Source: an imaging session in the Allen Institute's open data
# After a reward, motor cortex responds more strongly to the next trial

For 21 minutes, a mouse could earn water only by activating one neuron in its motor cortex. Mice usually get better at this within minutes. This one made no lasting gain. The neuron burst about twice a minute before the task and about twice a minute during it.

Yet a success changed what came next. Three cells that were busy during most failed trials fell silent after a reward, typically for ten seconds or more. The start of the next trial, marked by a tone and the withdrawal of the water spout, then often set off a group of movement-related cells, including the one that earned the water. After a failure, the same start did much less. Quick successes were three times as common after a reward. The effect lasted one trial, and it may reflect how the whole animal reacted rather than a memory held in this cortex.

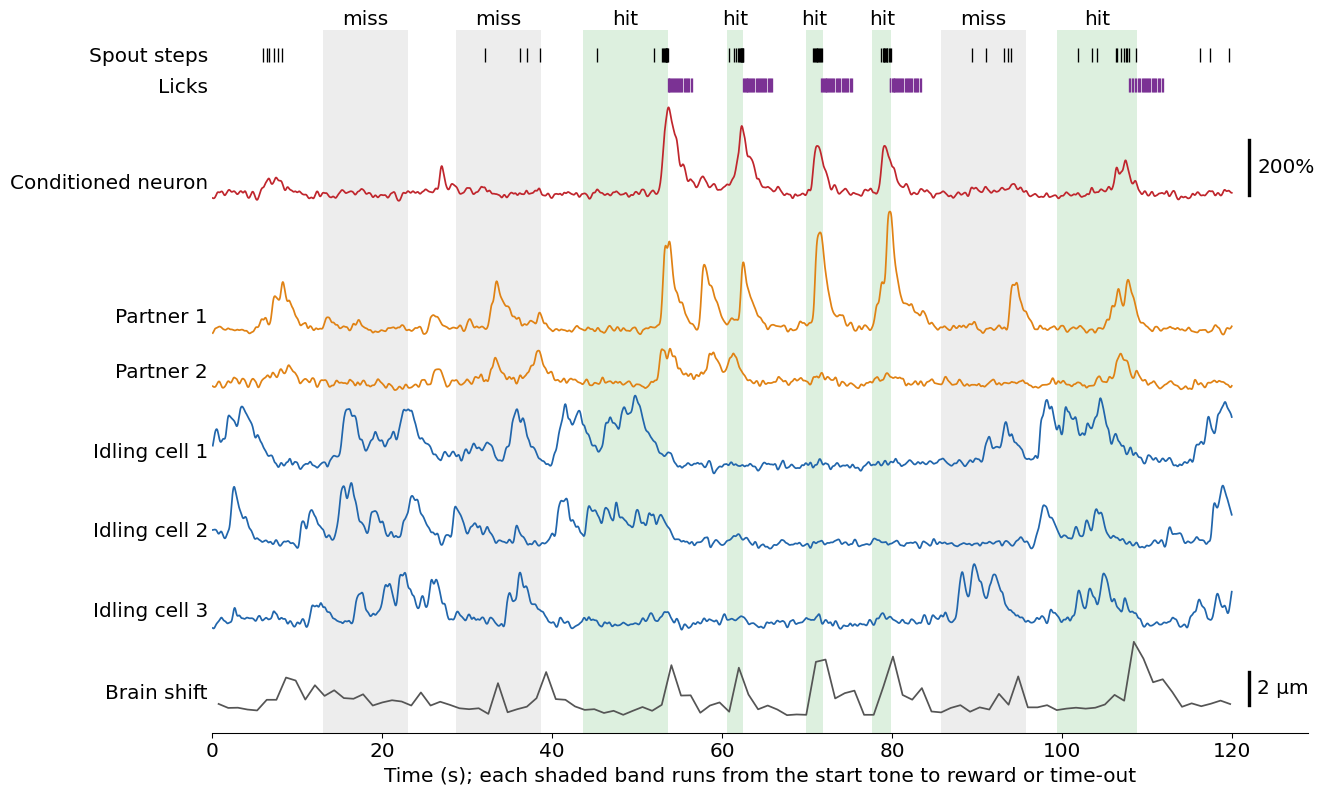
These two minutes, chosen as a clear example, show the pattern. The blue "idling" cells are busy during the misses. A late burst of the red neuron earns a reward, and three quick successes follow while the idling cells stay silent. When the run ends, they return.

## The circuit and the task

Layer 2/3 of motor cortex combines input from sensory cortex and thalamus and passes it to the deeper neurons that send commands out of the cortex. A brain-computer interface gives one of its cells, the conditioned neuron, a consequence chosen by the experimenter. The animal must find some way to make that cell fire.

Here 23 hand-picked cells were imaged 125 µm deep in the primary motor cortex of an 11-month-old female mouse. Her excitatory neurons made the slow calcium indicator GCaMP6s, which brightens when a cell fires. Activity is given as percent brightening above baseline, and a burst means a peak of at least 80%. About four minutes of rest preceded the task. Her earlier training is unknown.

Each of 92 trials began with a water spout withdrawing and, 0.2 seconds later, a tone. Whenever the conditioned neuron's brightness passed a threshold, the spout stepped toward the mouth, faster the brighter the cell. Eleven steps, or 6 mm, within 10 seconds made a hit, and a lick then released water. The next tone came about 7 seconds after a reward, or about 5 seconds after a miss, provided the neuron had been quiet for half a second.

The rig also scheduled 1 to 3 seconds of blue light after every trial, under a photostimulation protocol whose target is not recorded. The light lasted as long after hits as after misses, but was shortened one trial after a quick hit. No cell responded detectably to its start or end on missed trials.

No video or pupil record was available. Small sideways shifts of the brain under the microscope, measured about once a second, serve as an indirect sign that the mouse moved. All measurements below come from this one session.

## The conditioned neuron made no lasting gain

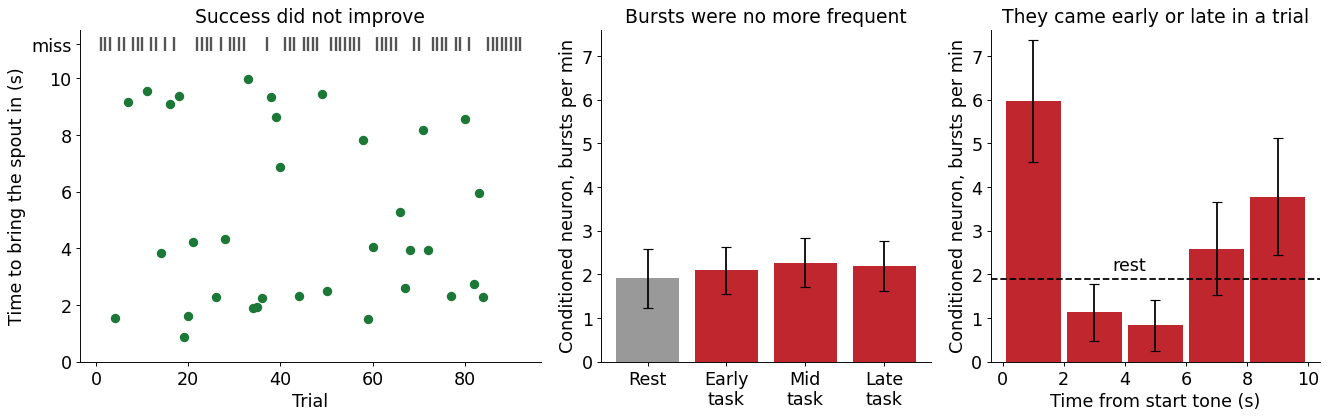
**Over the session, its output stayed near the resting level.** The mouse succeeded on 34 of 92 trials: 35%, 42% and 33% in successive thirds of the session. The conditioned neuron burst 1.9 times a minute at rest, and 2.1, 2.3 and 2.2 times a minute across those thirds (error bars show counting uncertainty). Its mean brightness was 19% above baseline both at rest and in the task. Rest held only eight bursts, so that comparison is loose.

There was a hint of early progress. From the first ten trials to trials 31 to 40, hits rose from 2 to 7 and the neuron's mean brightness from 15% to 28%. Neither trend was secure (p = 0.06 and 0.14), and only 3 of the next 16 trials succeeded.

Bursts decided the outcome. One occurred in 32 of the 34 hits and in only 6 of the 58 misses. The spout typically made nine of its eleven steps in the last second.

Across ten mice in a similar task, conditioned neurons increased their response 2.2-fold by trial 40, and hit rates rose with it (Daie and colleagues, bioRxiv, 2026). Up to that trial this mouse was not clearly different, so she may have made a brief gain and lost it.

Poor feedback is one possible reason that nothing lasted. That study put the threshold at the cell's median resting brightness. Here it stood 55% above baseline, so small increases earned little. Moreover, 48% of all steps, and 87% of those on misses, came from brief flickers while the cell's half-second average was still below threshold. Much of what the spout told the mouse was probably measurement noise. Lowering the threshold to 45% a little past halfway added steps on missed trials, from 4.2 to 5.6, but no hits (38% before, 36% after). The blue light is another candidate, since the mouse had earlier received brain injections of unrecorded content and no trial went without it.

**Its bursts did follow the trial's timing.** The neuron burst 6.0 times a minute in the first two seconds after the tone, with 12 of those 18 bursts on trials that followed a hit. The rate fell to 1.0 between seconds two and six, the same as between trials, then climbed to 3.2 in the last four seconds. The early peak is secure (p < 0.001 against the middle), and the late one less so (p = 0.02). Hits were accordingly fast or slow: 20 took under five seconds, 10 took over eight, and only 4 fell between. On misses, eight bursts began 8.8 to 10.8 seconds after the tone, too late to count.

The late rise may be a delayed attempt by a mouse that expects water by then. It could also be a reaction to the spout creeping closer, although the spout's position at six seconds did not predict a late burst. The session cannot settle this.

## Two groups of cells take turns

**The conditioned neuron fired as part of a movement-related group.** In the two seconds after a burst began, it brightened by 102% on average. One partner cell brightened by 97%, and two others by 36% and 41%. The brain shifted by 1.1 µm, against 0.2 µm at random times. Bursts that brought no reward also came with a shift (0.8 µm) and with the first two partners, so drinking does not explain the event. The first partner tracked brain shifts more closely than the conditioned neuron did, with correlations of 0.52 and 0.25.

The event could look more widespread than it was. Twelve of the other 22 cells brightened significantly, but so did the diffuse glow of surrounding axons and dendrites, judged from the quietest cells. With that glow subtracted, only the three partners kept a rise above 20%, and a fourth cell rose less reliably, by 17%. Nor were the bursts a simple optical effect of the shifts: during large shifts the conditioned neuron was at burst level only 21% of the time.

The coupling was lopsided. The first partner joined 31 of the conditioned neuron's 46 bursts, where chance would give about 13. The conditioned neuron joined only a third of the partner's 94. That partner also tripled its rate from rest to task, from 1.4 to 4.4 bursts a minute, although the second partner slowed, from 5.0 to 2.7.

A plausible reading is that the mouse tried to work the spout by moving, and that the shared drive behind those movements reached the conditioned neuron only some of the time. The movement often included reaching with the tongue. On 26 of the 34 hits the mouse touched the spout before it had arrived, and the rewarded lick came a median of 48 ms after arrival.

**Three cells did the opposite.** These idling cells were active, meaning more than 60% above baseline, for 31% to 60% of the middle of missed trials, when the brain was still. Two of them fired together (correlation 0.46) and shut off as the conditioned neuron began a burst. Their decline was half complete about 0.35 seconds before its rise was, with an uncertainty of 0 to 0.8 seconds. Because the indicator fades slowly, their spikes probably stopped earlier still. The third cell was more loosely tied and shut off about a second later.

This opposition was present before the day's task. The conditioned neuron and its first two partners were anticorrelated with the idling pair at −0.32 during the task and at −0.27 during the earlier rest. Among the 11 most active cells, the whole pattern of pairwise correlations at rest resembled that in the task (r = 0.51, p = 0.001). The interface had been attached to one side of an existing seesaw.

Suppression by movement is known in this layer. In whisker motor cortex, about half of layer 2/3 neurons reduce their firing as whisking starts (Movement Initiation Signals in Mouse Whisker Motor Cortex, Neuron, 2016). The likely mechanism here, though untested, is an input that excites one group while recruiting inhibitory neurons against the other. The conditioned neuron is unlikely to be the trigger, because the idling pair was already fading when it fired.

## Reward turns a short pause into a long one

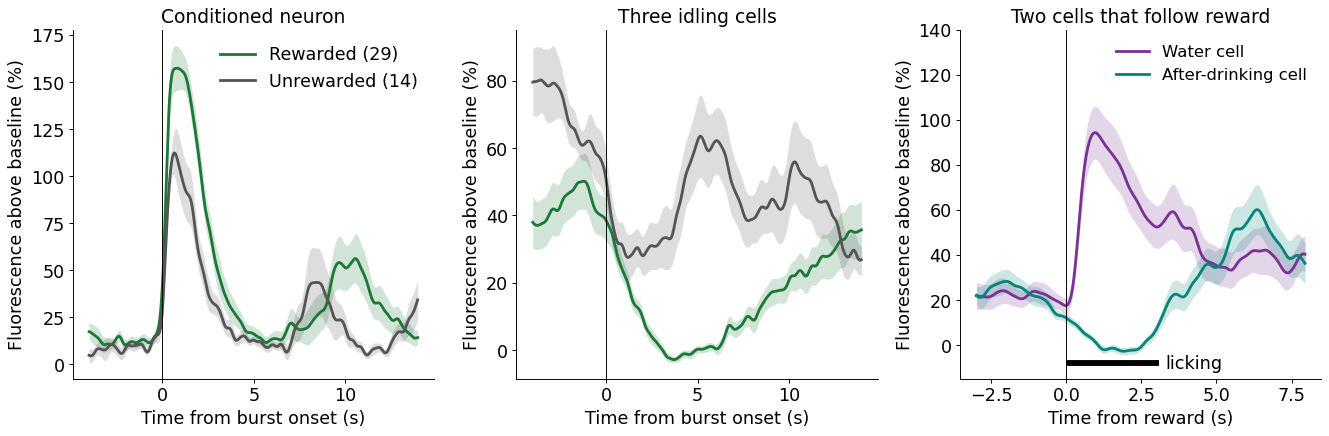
**After water, the idling cells stayed off two to three times as long.** Some bursts came too late or fell between trials, which allows a comparison of bursts with and without reward (shading shows standard errors). After unrewarded bursts, each idling cell was active again a median of 4 to 6 seconds after the burst began. After rewarded bursts, they took 13 to 15 seconds, or 12 to 13 when the next trial brought no further reward. Between seconds four and seven, they averaged 57% above baseline after 14 unrewarded bursts and 1% after 29 rewarded ones (p < 0.001). From one to six seconds after a reward, each was active less than 3% of the time.

Rewarded bursts were larger, and often began when the idling cells were already low. Neither fact explains the pause, which was just as deep after the smaller rewarded bursts and after those that interrupted strong idling activity. The surrounding glow did not dim, and the focus barely moved, so the silence belongs to the cells.

The pause outlasted drinking. Licking ran at nearly 8 licks a second and ended a median of 3.1 seconds after the reward. In the two seconds before the next tone, the idling cells were only beginning to recover, at 9% above baseline against 53% after a miss. The next trial's start and the movement it provoked probably stretched the pause further. In the last second before the tone, the 22 unconditioned cells together revealed the previous outcome with 79% accuracy on held-out trials, where chance is 50%.

The water itself may not be the whole cause. After a hit the spout also stayed by the mouth, and the mouse may have gone on swallowing or held a different posture. After near misses, which left the spout close but gave no water, the idling cells sat at an intermediate 31%.

Reward is known to activate VIP interneurons across the cortex, including motor cortex (Cortex-wide response mode of VIP-expressing inhibitory neurons by reward and punishment, eLife, 2022). These cells inhibit other inhibitory neurons and so can change which excitatory cells are free to fire. A signal of that kind, or a slower wave of arousal, could hold the seesaw to one side. That is a guess, since no interneurons were recorded.

**Two other cells marked stages of the pause.** A "water cell" reached half its peak 0.4 seconds after the rewarded lick and peaked at about one second. It responded to 22 of the 34 rewards and to none of six brief bouts of licking without fresh water. It also burst about four times a minute at rest, so it is no dedicated reward detector. Its delay would suit a response to water in the mouth or to swallowing.

An "after-drinking cell" was silent during licking and fired afterwards on 15 of the 34 hits, where chance would give about 8, peaking about six seconds after the reward. It burst once during rest and 50 times in the task, mostly at other moments. The third partner was similarly dormant, with one burst at rest and 84 in the task. Both were active within the first half minute, before any reward. The task setting probably switched them on, without any need for new learning.

## The start of a trial worked mainly after a reward

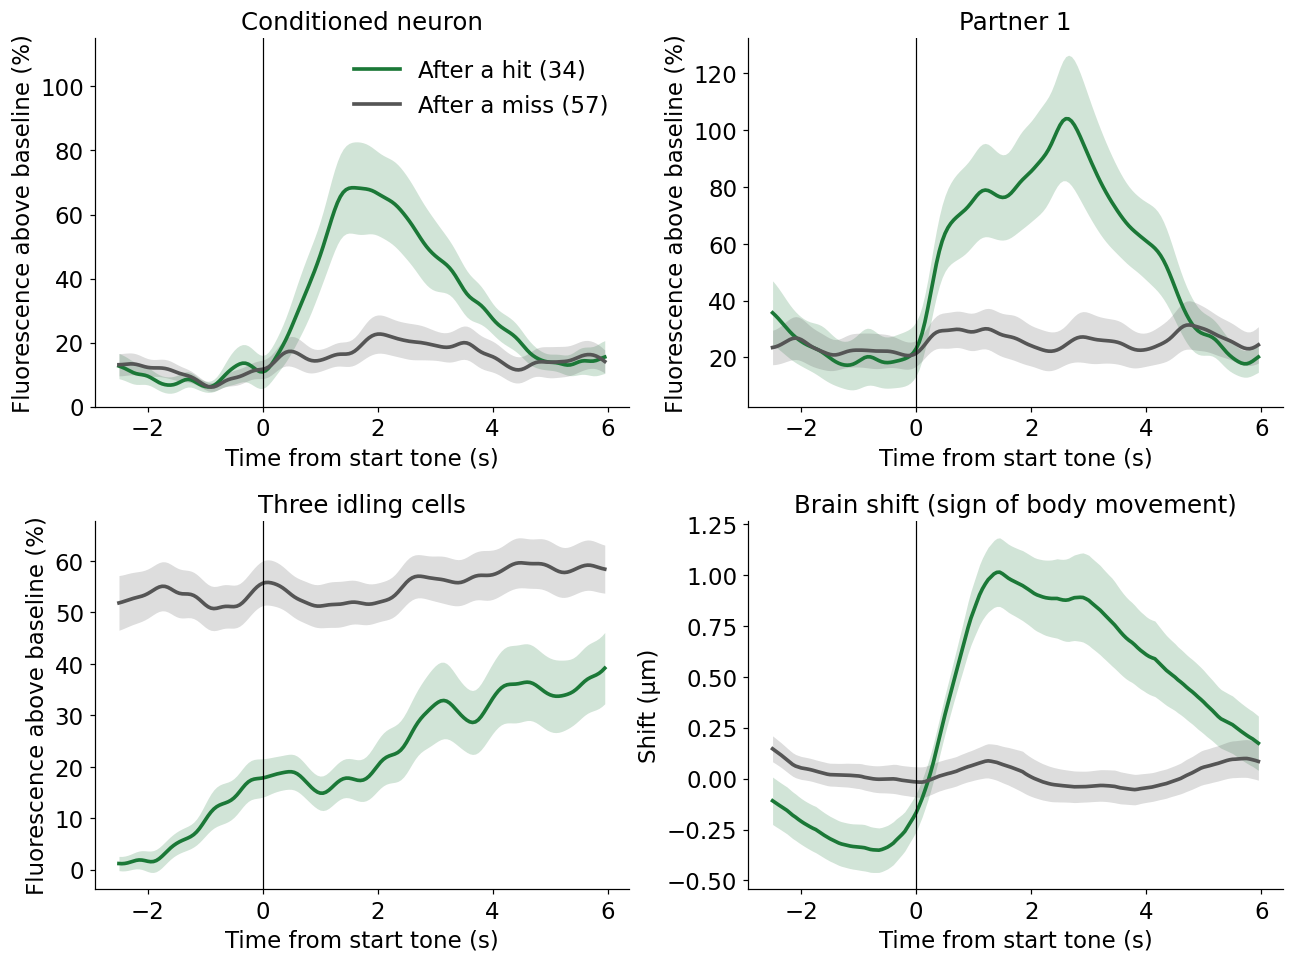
**The previous outcome predicted the response to the next trial's start.** After a hit, the conditioned neuron brightened by 44% from its pre-tone level in the 2.5 seconds following the tone. After a miss it brightened by 9%. For the first partner the figures were 58% and 6%, and the brain shifted by 1.0 µm against essentially zero (all p < 0.001). Twelve bursts of the conditioned neuron began within 1.3 seconds after a tone that followed a hit, against one in the three seconds before such tones.

This changed how quickly water came. A hit in under five seconds followed 13 of 34 hits (38%) but only 7 of 57 misses (12%; p = 0.008). Successful trials took a median of 2.5 seconds after a hit and 8.0 seconds after a miss. The overall chance of success differed less, 47% against 32%, which could be chance (p = 0.18). Streaks alone say little: a run of four hits, the longest here, appears in 69% of random reorderings of the trials.

The effect lasted one trial. Once a miss had intervened, about 21 seconds after the reward, fast hits were equally rare whether the trial before it had been a hit (2 of 18) or a miss (5 of 38). A slow drift in motivation would not reset so quickly. Nor was the group's response just a by-product of the quick successes. With those trials left out, the conditioned neuron barely responded, but the first partner still rose by 39% after a hit and by 1% after a miss.

The trigger need not be the tone. The spout withdraws at almost the same moment, and farther after a hit, which might make a stronger stimulus. After 14 near misses it withdrew 4.4 mm on average, about three quarters of the usual distance, and neither the partner nor the brain shift responded. But only four of those had come within two steps of the goal, so withdrawal from right beside the mouth could still be special. A recent burst might also make another more likely, even without water. An early burst followed 3 of 13 misses that contained a recent burst and 4 of 44 that did not, too few to judge.

One result argues against the idling cells being the gate themselves. Among trials with the same previous outcome, their activity before the tone did not predict a fast hit. The population as a whole did not predict one either. Their silence probably marks a state that is set elsewhere. The simplest guess is that a just-rewarded mouse is alert and answers the start of the trial with a movement, which recruits the partner group and sometimes the conditioned neuron.

## What this says about the circuit

In this patch of layer 2/3, two opposed groups of excitatory cells existed before the task began. The conditioned neuron was an unreliable member of the group that accompanies movement. After a reward the other group stayed silent for seconds, and the next trial's start was much more likely to recruit the movement group. That made successes quicker, though not clearly more frequent, while the conditioned neuron's overall output stayed about the same.

Quick successes in a brain-computer interface may therefore arise from a passing state that looks briefly like learning. How general this is remains open. The cells were few and hand-picked, the groups were recognised in the same recording that describes them, and body movement was inferred. Video of the animal, together with occasional free rewards and withheld rewards, would show whether the carry-over comes from the water, the spout or the movement.

